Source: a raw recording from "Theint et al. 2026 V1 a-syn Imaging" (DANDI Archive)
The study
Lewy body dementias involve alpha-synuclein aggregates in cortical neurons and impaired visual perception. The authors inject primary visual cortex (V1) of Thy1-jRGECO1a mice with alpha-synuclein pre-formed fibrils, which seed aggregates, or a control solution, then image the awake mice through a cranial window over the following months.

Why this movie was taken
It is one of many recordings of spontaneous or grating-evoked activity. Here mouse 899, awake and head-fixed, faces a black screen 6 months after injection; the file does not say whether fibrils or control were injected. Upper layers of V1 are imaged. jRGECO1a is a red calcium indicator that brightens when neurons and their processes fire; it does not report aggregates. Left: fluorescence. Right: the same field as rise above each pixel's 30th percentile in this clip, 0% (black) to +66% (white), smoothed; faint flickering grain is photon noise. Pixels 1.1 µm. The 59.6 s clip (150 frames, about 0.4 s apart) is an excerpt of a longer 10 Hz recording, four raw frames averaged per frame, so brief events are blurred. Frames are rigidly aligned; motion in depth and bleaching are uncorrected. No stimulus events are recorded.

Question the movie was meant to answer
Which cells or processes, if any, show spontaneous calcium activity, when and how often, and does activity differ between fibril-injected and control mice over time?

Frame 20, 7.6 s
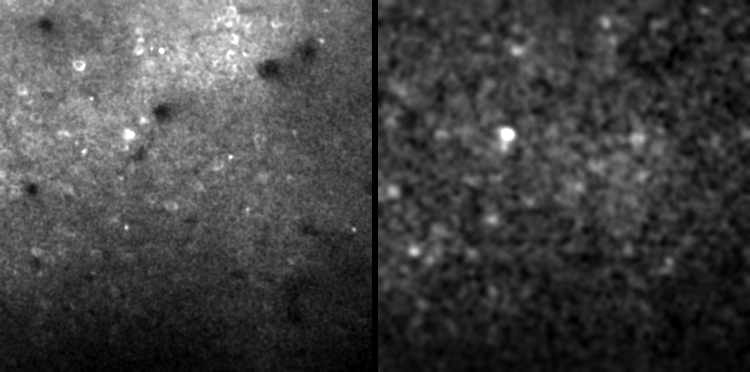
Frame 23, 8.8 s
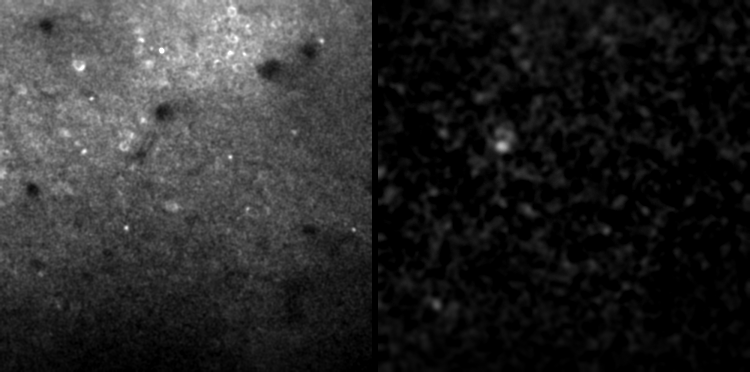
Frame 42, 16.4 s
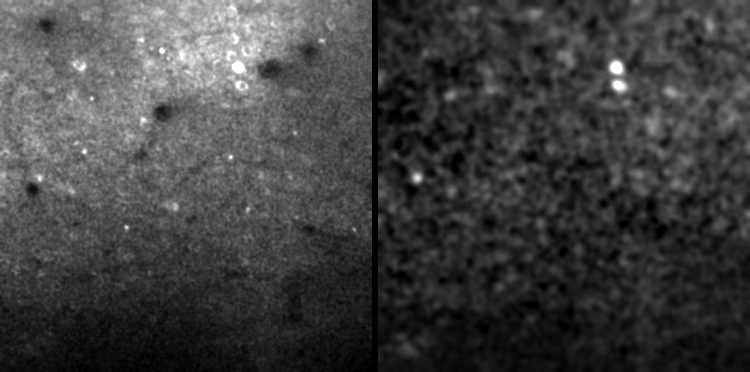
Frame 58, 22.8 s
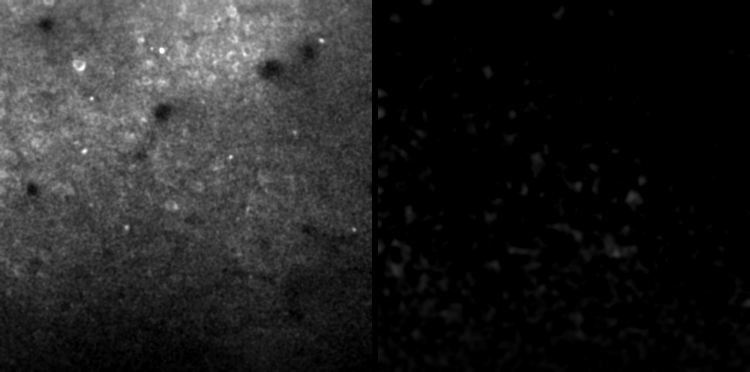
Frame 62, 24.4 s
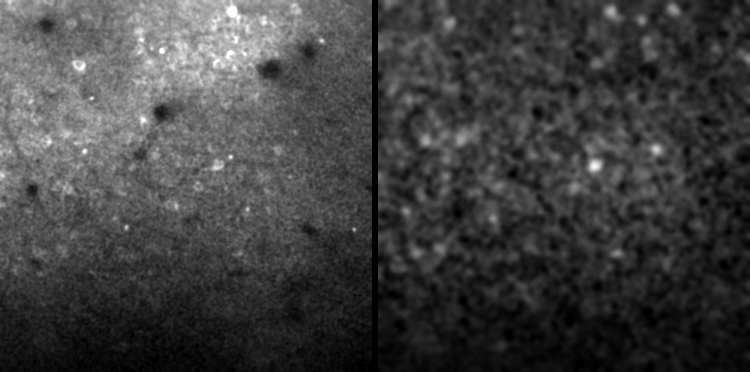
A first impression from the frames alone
The same widely separated neurons appear to rise together twice, about 33 s apart. Seen: at 3.2 s the vessel-bordering soma, the soma below the second vessel and a weaker soma in the open tissue are raised together. At 36.4 s signals at apparently the same three places are among the strongest in the field. Each can also act apart: the soma below the vessel is bright at 7.6 s without the others, and the open-tissue soma leads at 24.4 s and is raised again at 40.8 s. Established: spontaneous cortical activity can reuse groups of co-active neurons. Inference: a loosely bound ensemble was recruited twice. The rival is that tissue returned to a similar depth both times, since texture is most altered at 36.4 s. The notes treat the two events separately. Matching was by eye, and two coincidences among many active cells could be chance.

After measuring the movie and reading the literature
Some neurons fire together twice, probably by chance
In a one-minute recording of a mouse's visual cortex, two of the three named neurons lit up together twice about 33 seconds apart, but in randomised versions of the same activity a repeat at least this large turns up somewhere almost every time, so it does not show that the cells form a linked group.

The test that matters most came out against the finding, and three others could not be run: the full 10 Hz recording, the same cells in other sessions, and behaviour. When activity is shuffled keeping each cell's rate and the population's rate, 97% of shuffles contain some pair of moments sharing at least as many cells (5) as these two.

In the resting visual cortex, small groups of neurons often fire within the same fraction of a second. The first reader saw three separated cells do so twice, about 33 s apart. Two of the three do: the soma beside the vessel (A) and the soma below the second vessel (B) rise together at 2.4-3.6 s and 36.4-36.8 s, by 39-62%, with matching images. These are two of about five active episodes of each cell. The stronger open-tissue soma at 3.2 s lies 27 µm from the bright one at 36.4 s, when it is silent. The later soma is only marginal in the first episode, one frame late, and its active shape shifts between events. An unnamed soma, D, repeats better.

Return to a similar depth is an unlikely main cause. Frame 92 has the clip's poorest texture match, frame 8 a normal one. None of the ten frames most like frame 92 has these cells up together, and A, B and D survive regression on tissue texture. But their traces do covary with texture, and frame 93 resembles frames 9 and 10, so depth is not excluded.

Is it an ensemble? A and B would coincide about once by chance (p 0.3-0.4). Adding C2 or D gives p 0.01-0.03, but these sets were chosen after viewing, and thousands of triplets recur in this field. The episodes share 6 sites vs 2.9 expected (p 0.04), and their population vectors are in the top 0.5%: favourable, but uncorrected. The movie as a whole has more repeats than the null, driven by other moments too, and not robust to dropping poorly matched frames. Of five other movies, two show a clear excess; none shows this field.

Seen: a co-rise of A, B and D. Inferred: chance overlap of busy bursts, perhaps with mild coupling or shared state. Averaging over 0.4 s could merge loosely timed firing, and a 60 s excerpt cannot establish recurrence. Recurring spontaneous ensembles in awake mouse V1 are already published (PMC8376248); nothing new is established here. The source paper could not be read and the injection is unknown, so nothing is said about alpha-synuclein.

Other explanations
1. A genuine ensemble recruited twice, about 14%. For: the uncorrected p values above. Against: search-wide test, post hoc choice, frequent separate activity, mismatched or marginal third member.
2. Shared arousal, movement or brain state, about 13%. No behaviour in the file, so untested.
3. Tissue at a similar depth both times, about 8% as main cause. Against: frame 8 has normal texture match (0.886) while frame 92 has the clip's lowest (0.848); of the 10 frames most like 92 in texture, none has A, B or D together; A, B and D keep z 3.6-6.0 at frame 92 and 5.0-8.8 at frame 8 after regressing out texture components; fixed puncta recover by frame 93 (z +0.4) while A, B and D stay raised. For: the traces do covary with texture components (R2 0.18-0.36, above shifted nulls); frames 9 and 92 are at the 93rd percentile of residual texture similarity, and frames 20 and 92, where B and D are both up, at the 98th; frame 93 resembles frames 9 and 10; after regression A and B drop to z 1.1 and 1.8 in frame 10, the frame where C2 joins. Texture components may contain real firing, so this cuts both ways.
4. Mismatched identity: shown for C1 vs C2; excluded for A and B.
5. Averaging, excerpting or display: 4-frame averaging can merge firing up to 0.4 s apart, so synchrony finer than that is untested; a 60 s excerpt of 300 s may show or hide repeats; baselines come from this clip. These could make loosely timed events look joint, but cannot create A, B and D, which show in the fluorescence panel after local neuropil subtraction. There is no depth projection, but out-of-focus light is possible.

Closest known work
Nearest: PMC8376248 (opened, passages), Long-term stability of cortical ensembles. Same: awake mouse V1 layer 2/3, two-photon, spontaneous activity before a static screen, recurring co-active groups tested against shuffles. Differs: GCaMP6, 5 min sessions, six mice, cells tracked for weeks, no fibrils. Left as new here: nothing established.
PMC8643497 (opened, passages), fibril-seeded mice, S1, awake two-photon. Same: co-activity in a fibril model, compared with circular shifts. Differs: pairwise correlations raised during whisking, no difference when stationary, no ensemble repeats.
PMC2599887 (not opened; abstract beginning): whether precise repeats exceed chance; intracellular, millisecond scale.
PMC11015011 (not opened; abstract): V1 ensembles during visual stimulation, not spontaneous.

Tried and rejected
C as one clean mask: not supported. Depth as the shared cause: not supported by texture match, puncta or texture regression, though some measures lean towards it. Extra members: E (280,158), patch r 0.48, rejected; G (60,227), z only 3.0 at the first time, weak. All-ROI statistics gave a larger excess in several movies; replaced by ROIs over 18 px apart because neighbours can share a cell. Ranked by excess over chance with all ROIs, frames 8 and 92 are unremarkable (732 of 10,153); with separated ROIs they rank 4th-10th of 1,081 bin pairs by raw overlap, so prominence depends on method. Field matching across movies failed.

